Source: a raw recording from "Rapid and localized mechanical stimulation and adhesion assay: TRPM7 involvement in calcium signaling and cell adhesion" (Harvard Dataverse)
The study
The authors vibrate a soft gel beside cultured human umbilical vein endothelial cells (HUVECs) with a glass probe and film intracellular calcium. One series varies the gel coating; the other compares siRNA against the ion channel TRPM7 with non-targeting siRNA.

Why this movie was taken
It is one of many single-field recordings collected to compare conditions, here TRPM7 siRNA given 2 days earlier, on a fibronectin-coated 20 kPa polyacrylamide gel at 37 C. Left: DIC. Right: same field, YPet/ECFP ratio of the Cameleon calcium sensor (higher = more calcium; blue <=1.5, cyan 2.0, green 2.7, yellow 3.7, red >=5). Brightness follows sensor fluorescence; colour in dim areas is unreliable. 40x widefield; pixel size not recorded (about 0.4 µm, inferred). 17 unevenly spaced frames over 356 s: five at 0-120 s, then 212, 216, every 10 s from 226 to 296, 326 and 356 s. The stimulus (about 207 Hz, probe about 6 µm from the cell edge) fell in the unfilmed gap between frames 5 and 6; probe position is not logged. Fluorescence was smoothed and background-subtracted, without bleach or drift correction.

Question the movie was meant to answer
Does the calcium ratio in a TRPM7 siRNA-treated cell differ before and after the vibration, and if so where and for how long?

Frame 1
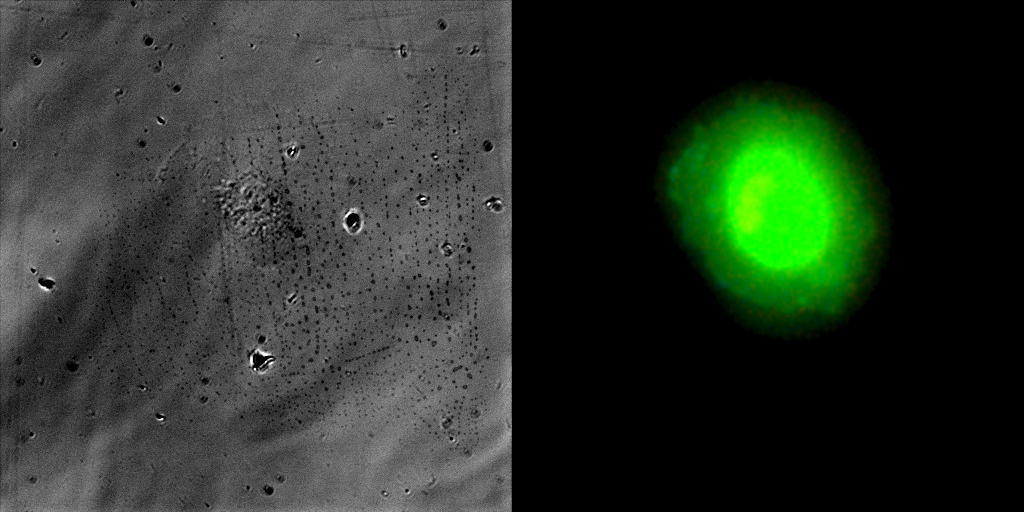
This single endothelial cell is resting before any vibration, with a moderate calcium signal through its body. The Cameleon ratio is about 2.8 across the bright centre and higher, about 3.1, in a crescent on one side of it, over part of the granular, organelle-rich region in DIC. The thin margin reads a little lower, about 2.7, on the flank beside the granules, though dim sensor makes that uncertain. Greater cell thickness around the nucleus probably accounts for much of the central brightness, which does not itself mean more calcium. The cell is spread thin on the gel, with a faint ridge in DIC matching one edge of the sensor signal.

Endothelial cells normally keep cytosolic calcium low by pumping it out across the plasma membrane and into the endoplasmic reticulum. Calcium rises when membrane channels open or the reticulum releases its store. Integrins bound to fibronectin link the gel to the actin cytoskeleton, so vibrating the gel could load the membrane and its channels. In other HUVECs on vibrated gels, stretch-activated entry starts the response and store release spreads it through the cell (PMC3203865).

TRPM7, a channel-kinase that passes calcium and magnesium, is a candidate route for such entry. The siRNA should have reduced it, but knockdown cannot be seen here. The test is whether a response survives. One frame cannot show whether this baseline is steady, and a Cameleon ratio without calibration gives no absolute concentration.

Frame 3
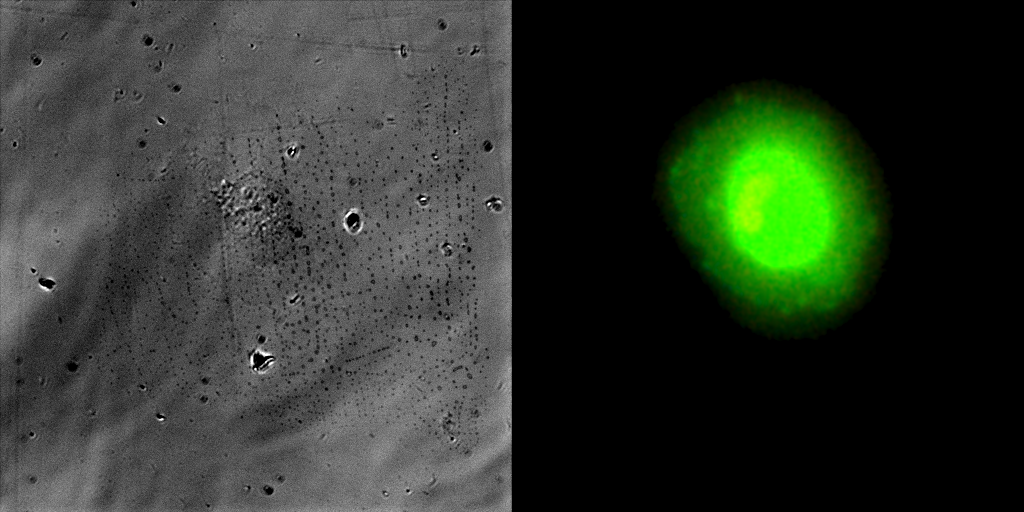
The cell is still at rest, but its calcium reading is already creeping upward. By the recording schedule this frame falls at 60 s, and over that minute the Cameleon ratio climbs about 4%, from 2.8 to 2.9 in the thick centre and from about 3.1 to 3.2 in the crescent over the granular region. The thin margin gains the same fraction, so the whole cytoplasm shifts together, with no wave and no point of origin. A small change in the balance between calcium leak and pumping could do this, and so could a cell-wide pH change acting on YPet or drift of the sensor itself.

The crescent keeps its place, its shape and an excess of about 9% over the rest of the centre. A patch this constant is unlikely to be a brief release of stored calcium. It probably reflects a standing regional difference, or a local effect of organelles or autofluorescence on the ratio.

The sensor outline is unchanged, so the cell is neither retracting nor spreading. The DIC ridge has shrunk to a short stub, perhaps through membrane movement or a small focus shift. Any later response must exceed this steady rise.

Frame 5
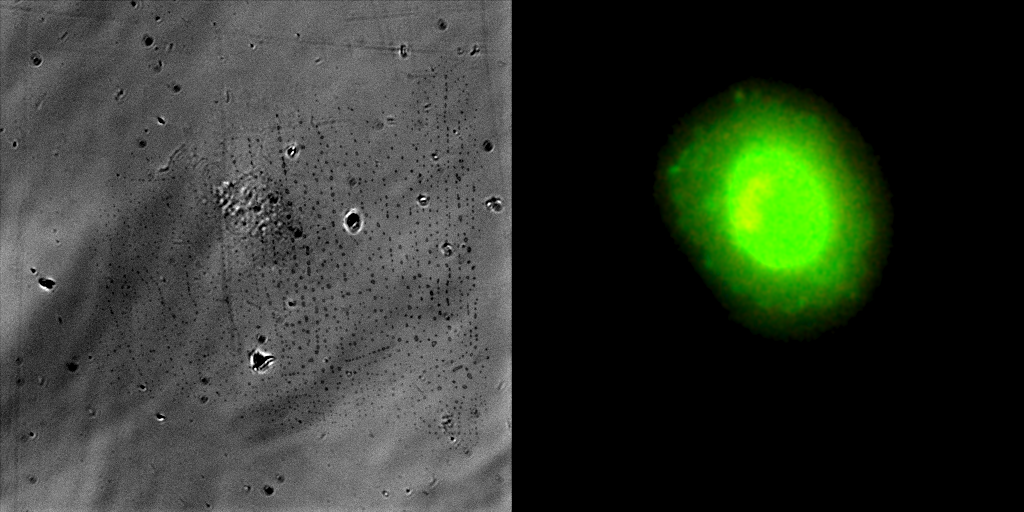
The cell remains at rest, with an active edge and a calcium reading that keeps rising. By the recording schedule this frame falls at 120 s. Between 60 and 120 s the Cameleon ratio gains a further 3-4%, from 2.9 to 3.0 in the thick centre and from 3.2 to 3.3 in the crescent, and the margin keeps pace, with no wave. Because excitation passes through ECFP, losing ECFP to bleaching would dim both emissions more than it changed their ratio, and the sensor shows no loss of brightness. Slow calcium accumulation or a cell-wide pH shift is therefore at least as likely as bleaching. The baseline before stimulation is a slope, and later frames must be compared with that slope.

In DIC a short wavy ridge reappears by 90 s along the margin beside the granular region and is still there, slightly reshaped, at 120 s, so its earlier fading was not a lasting loss. It is probably a small membrane ruffle, pushed up by actin polymerisation. A compact sensor-bright spot sharpens at about the same part of the edge, as a fold holding more cytoplasm would produce. A second spot sharpens elsewhere on the rim, however, so a slight focus change may contribute. Neither spot reads clearly higher in ratio, so there is no sign of local calcium entry.

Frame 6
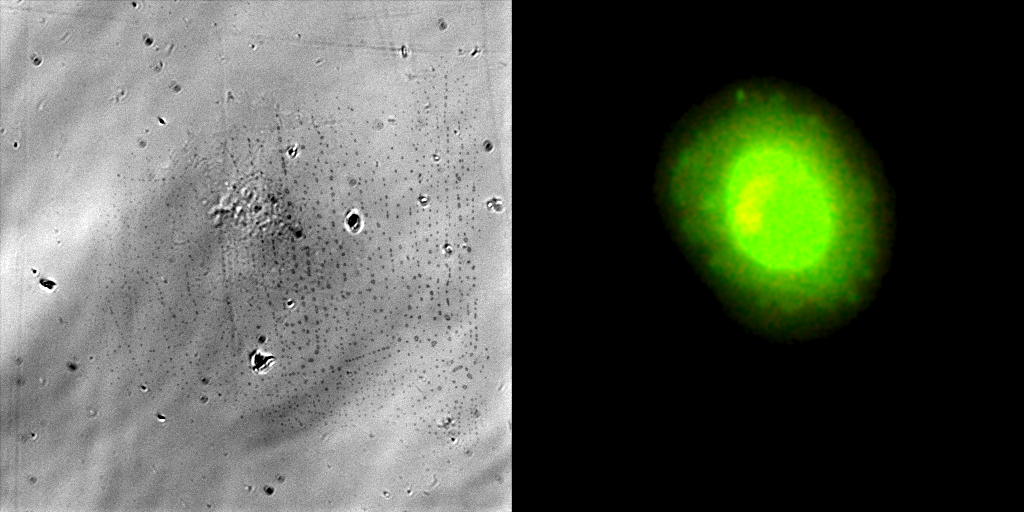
The cell has now been vibrated, and its calcium shows no jump. By the recording schedule this is the first frame after the stimulus, at 212 s, and 92 s went unfilmed. Across that gap the Cameleon ratio rises about 4%, from 3.0 to 3.2 in the thick centre and from 3.3 to about 3.5 in the crescent. That is where the slowing rise of the first two minutes would have carried it anyway. Every broad part of the margin follows within about 2%, so no flank stands out as a site of local entry.

In similar experiments, untreated HUVECs all responded, 80% through the whole cell and 20% near the probe, with changes within 10% counted as no response (PMC3203865). Filming resumed as soon as the probe was lifted, so a large transient would have had to clear within seconds. Reduced TRPM7 entry would fit the silence, but so would poor force transfer or an unresponsive cell.

The granules have changed most: those on the margin side now jut toward the margin as a lobe. Organelle transport during the gap or displacement by the vibration could each have moved them. The sharp ridge has flattened into a diffuse patch and its sensor spot has almost gone, as a ruffle folding back would leave it, though focus also shifted slightly. The sensor outline holds, so the cell stays spread.

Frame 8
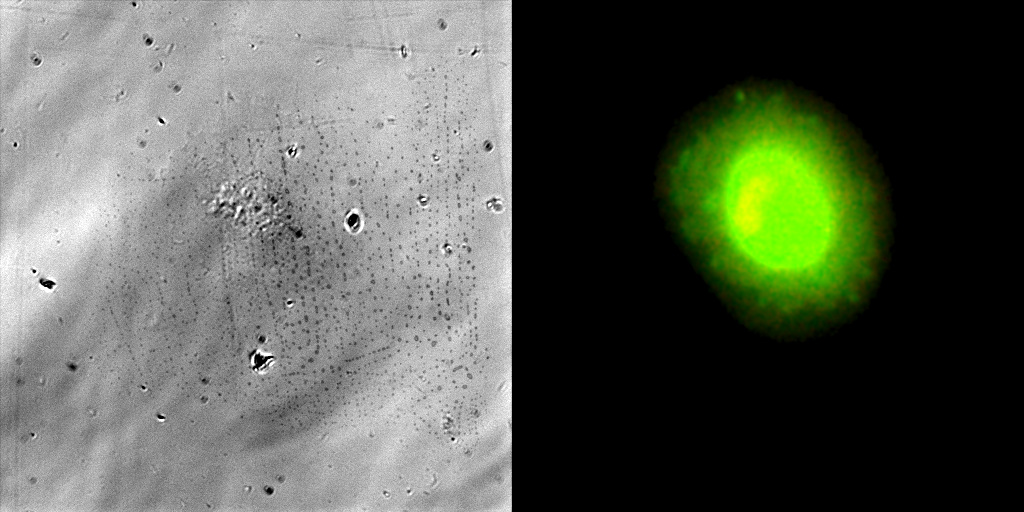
The vibrated cell gives no sign of a calcium response in its first filmed seconds. By the recording schedule this frame falls at about 226 s, and over these 14 s the Cameleon ratio gains less than 1%, staying at about 3.2 in the thick centre and about 3.5 in the crescent by the granular region. That matches the slow rise already under way before the stimulus. A transient being cleared by pumps would be falling now, and an advancing wave would lift one region first; neither appears. Reduced TRPM7 entry could explain this, but so could poor force transfer or an unresponsive cell.

The clearest activity is among the organelles. The lobe of granules on the margin side juts farthest at 216 s and is already rearranging and drawing back by 226 s, while granules in the middle of the cluster hardly move. Motor-driven transport is the likely cause, perhaps with relaxation after the vibration. The neighbouring margin shows only a faint wavy line that firms slightly, too little to call renewed ruffling.

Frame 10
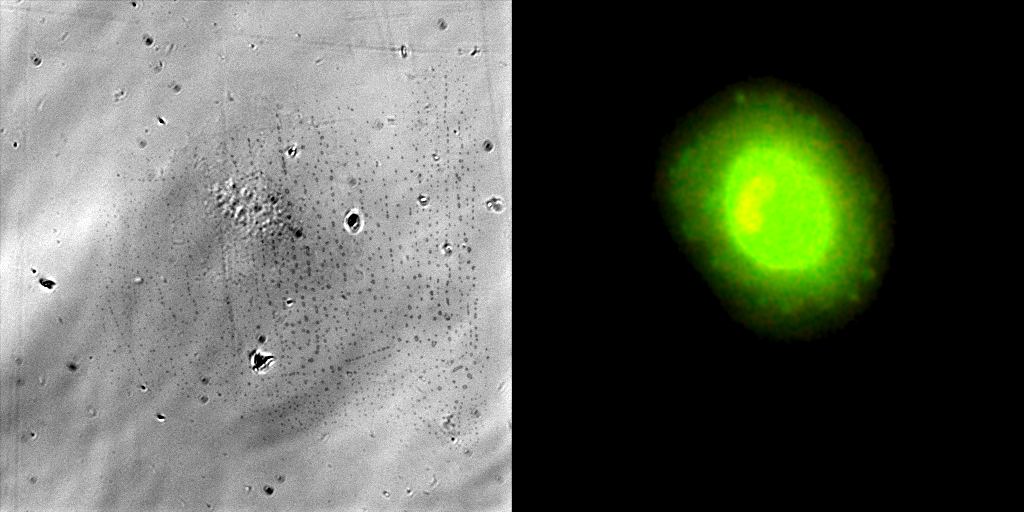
By the recording schedule this frame falls at about 246 s, and the cell still shows no calcium response to the vibration. Over these 20 s the Cameleon ratio gains under 1%, remaining about 3.2 in the thick centre and reaching 3.5 in the crescent over the granular region. The rate, about 0.08 per minute, is slightly below the rate just before the stimulus, and no wave crosses the cytoplasm. The crescent rises only by the same fraction as the rest, so this small gain gives no evidence for TRPM7-independent entry or store release.

The lobe of granules that had jutted toward the margin is drawn back into the cluster by 236 s, after which the granules shift less. That fits organelle transport, or a cytoskeletal network settling after disturbance. One sensor-bright spot at the rim dims while small spots on the opposite flank stand out more, without a clear ratio rise. Changing membrane folds could do this, though focus may contribute. The sensor outline holds, so the cell shows no retraction.

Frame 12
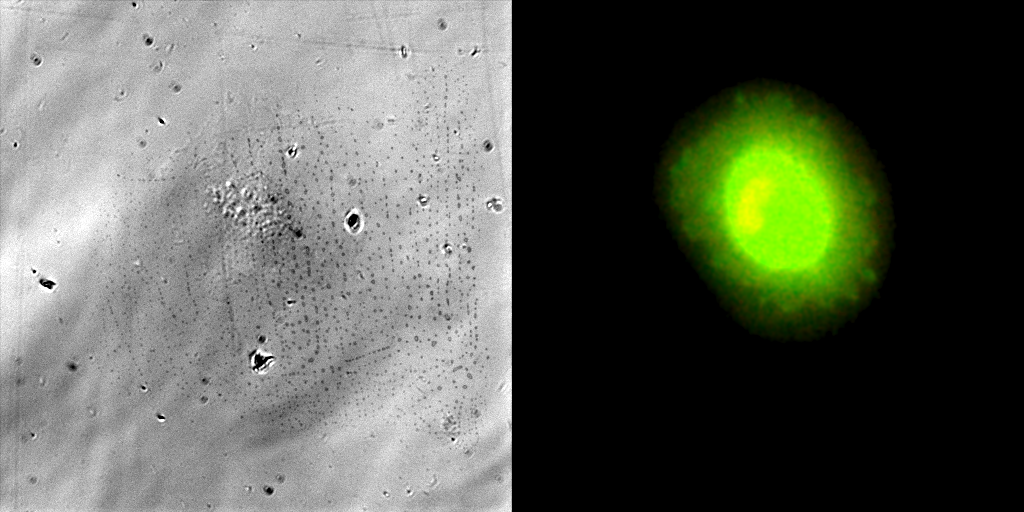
By the recording schedule this frame falls at about 266 s, and the cell's calcium reading continues its slow rise. Over these 20 s the Cameleon ratio gains under 1%, still about 3.2 in the thick centre and 3.5 in the crescent, which keeps its place, its shape and its roughly 9% excess. No wave or new local peak appears. The reading does not decay, as I would expect if pumps were clearing a calcium transient, and it does not level off like a plateau. It simply carries on along the slope seen before the vibration, now somewhat shallower. A gradual shift of calcium balance or of the sensor explains this better than a response to the stimulus.

The cell's edge changes only in detail. The rim spot that was bright after the stimulus keeps fading, while one on the opposite flank gains, neither with a clear ratio rise, which could be shifting membrane folds or focus. The granules rearrange only slightly within their cluster, and the unchanged sensor outline shows no large-scale contraction.

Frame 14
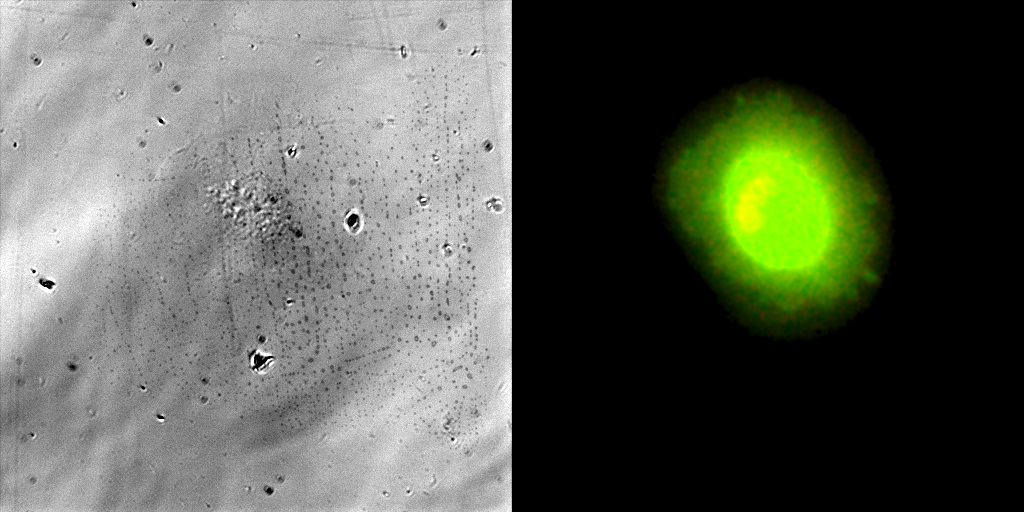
By the recording schedule this frame falls at about 286 s, and the cell's calcium reading edges up by about half a percent over 20 s. The Cameleon ratio is now near 3.3 in the thick centre and about 3.55 in the crescent beside the granular region. The thin periphery rises by about the same fraction, without a front spreading inward, so it shows no calcium entry of its own. With neither a decay nor a faster rise, the frames give no sign of a sustained response or of oscillating store release.

The cell's margin remains active. A faint wavy ridge becomes clearer near the granular cluster, mainly along a different stretch of the edge from the earlier one, probably another actin-driven ruffle. A rim spot on the opposite flank brightens without a clear ratio change; focus may contribute to both. The granules keep shifting locally, so organelle movement continues while the sensor outline holds.

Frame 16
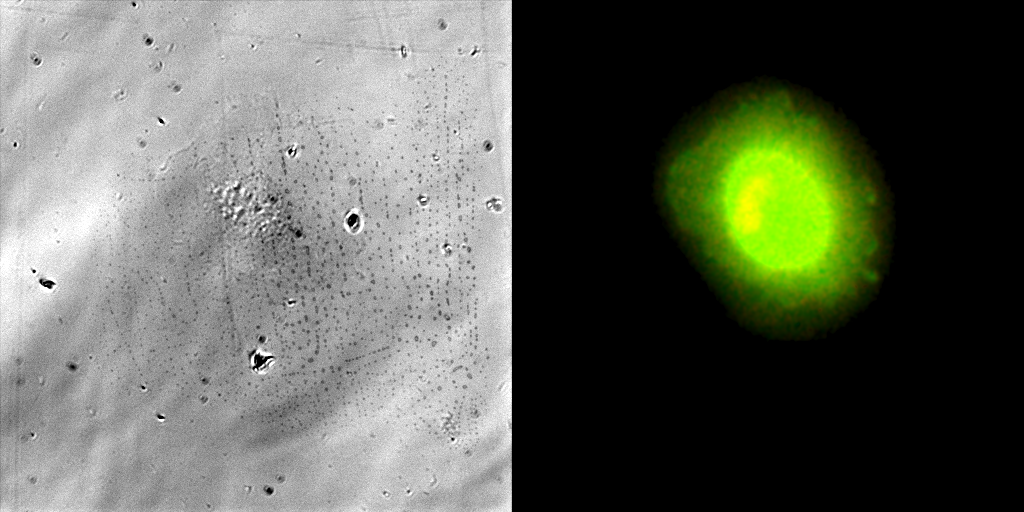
By the recording schedule this frame falls at about 326 s, 40 s after the previous note, and the cell's calcium reading has risen by another 1%. The Cameleon ratio is about 3.3 in the thick centre and approaches 3.6 in the crescent, which keeps the same proportion to its surroundings. The cytoplasm around the centre rises with it, without a front. The rise continues to slow, to less than half its opening pace, as it would if the cell were easing toward a new balance of calcium leak and pumping, or of pH. Bleaching caused by each exposure is a weaker explanation, because the rise does not speed up or slow down with the number of frames taken per minute. A vibration-induced transient would probably be falling by now, and nothing falls.

The wavy ridge beside the granular cluster becomes more distinct, and spots on the opposite flank sharpen without a clear ratio rise. Continued actin-driven ruffling would fit, with focus contributing. The sensor outline holds, so the cell stays spread.

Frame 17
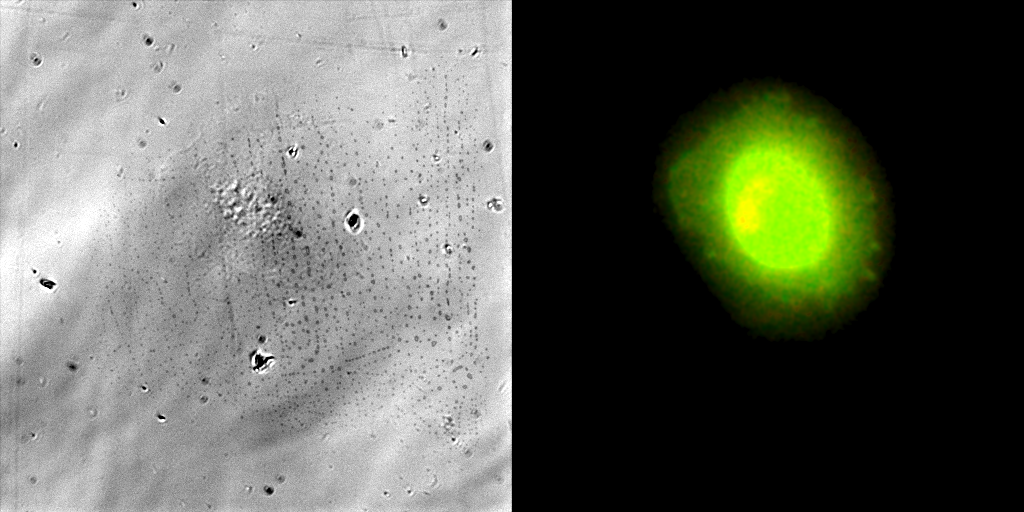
By the recording schedule this last frame falls 30 s after the previous one, at 356 s, and the cell ends on the same slow rise. The Cameleon ratio gains under 1%, to 3.3 in the thick centre and 3.6 in the crescent over the granular region. The crescent's lower end gains slightly more than the rest, within the small scatter between frames, and nothing spreads into the cytoplasm. Over about 140 s of filming after the vibration, no step, wave, decaying peak or oscillation appeared. That fits reduced TRPM7 entry, but some cells may fail to respond for other reasons, so this one recording cannot attribute the silence to the siRNA.

The wavy ridge beside the granules fades and spots on the opposite rim soften, as ruffles folding back would, though focus may explain both. The sensor outline holds, so the cell remains spread after the stimulus.

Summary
This endothelial cell keeps cytosolic calcium low by balancing leak and channel entry against pumps in the plasma membrane and reticulum. In other HUVECs on vibrated gels, stretch-activated entry starts a response that store release then spreads (PMC3203865). TRPM7, the proposed entry route, should be depleted here, but the movie cannot show that.

Using recording-schedule times, the Cameleon ratio rises in one smooth, slowing curve: in the thick centre 2.8 at 0 s, 3.0 at 120 s, 3.2 at 212 s and 3.3 at 356 s. Centre, margin and the crescent over the granules all gain about 17%, so the whole cell moves together. No step, peak, decay or oscillation interrupts the rise.

Meanwhile, the margin beside the granules forms and loses small ridges, probably actin-driven ruffles. A lobe of granules juts toward the margin in the first frames after the vibration and is drawn back by 236 s. The sensor outline changes little, so the cell neither retracts nor contracts strongly.

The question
The ratio is higher after vibration than before, everywhere and by the same proportion, but the vibration does not appear to be the reason. The rise was under way from the first frame, and the 4% gained across the unfilmed gap is what its earlier slope predicts. No broad sector of the margin departs from the rest by more than about 2%. There is therefore no detectable response, and no duration to give.

A large missed transient is unlikely, because filming resumed as soon as the probe was lifted. In companion recordings, responses outlast the gap: one non-targeting cell shows a flank rising by half and fading over about half a minute, and another stays at the top of the scale for about three minutes. A response of a few percent, or one over within seconds, could still be hidden.

The silence cannot be credited to the siRNA from this cell. Of three other TRPM7 siRNA cells, one doubled its ratio and recovered within about two minutes, one from this dish rose modestly and stayed raised, and one from this dish showed no rise.

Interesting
1. The crescent above the granules keeps a ratio about 9% higher than the rest of the centre in every frame, even while both rise. So fixed a proportion suggests a local optical or sensor effect, such as organelle autofluorescence or pH, more than an independent calcium store, though a standing calcium difference is possible. Organelle dyes, sensor-free cells and a calcium-insensitive Cameleon would separate these.

2. The ratio rises before vibration and slows with elapsed time, not with the number of exposures, while the sensor shows no net loss of brightness. That argues against exposure-driven bleaching, provided the lamp was shuttered between frames. Two other cells in the same dish drifted before stimulation in opposite directions, so a drift common to the microscope is also unlikely. A slow change in calcium or pH is my preferred reading. A non-targeting cell also crept upward, so TRPM7 loss is not needed. A pH sensor, varied light doses and calibration with ionomycin and EGTA would test it.

3. Ridges recur beside the granules, and at 120 s one coincides with a sensor-bright spot, as a membrane fold would. TRPM7 is linked to adhesion sites and actomyosin contractility (PMC8429465), yet TRPM7-silenced HUVECs kept normal actin organisation (PMC10052067), so ruffling here need not reflect knockdown. I am moderately sure these are ruffles, since focus also varies. Whether the vibration moved the granule lobe is open. Labelled actin, a membrane marker and filming through the stimulus in both siRNA groups would test both.

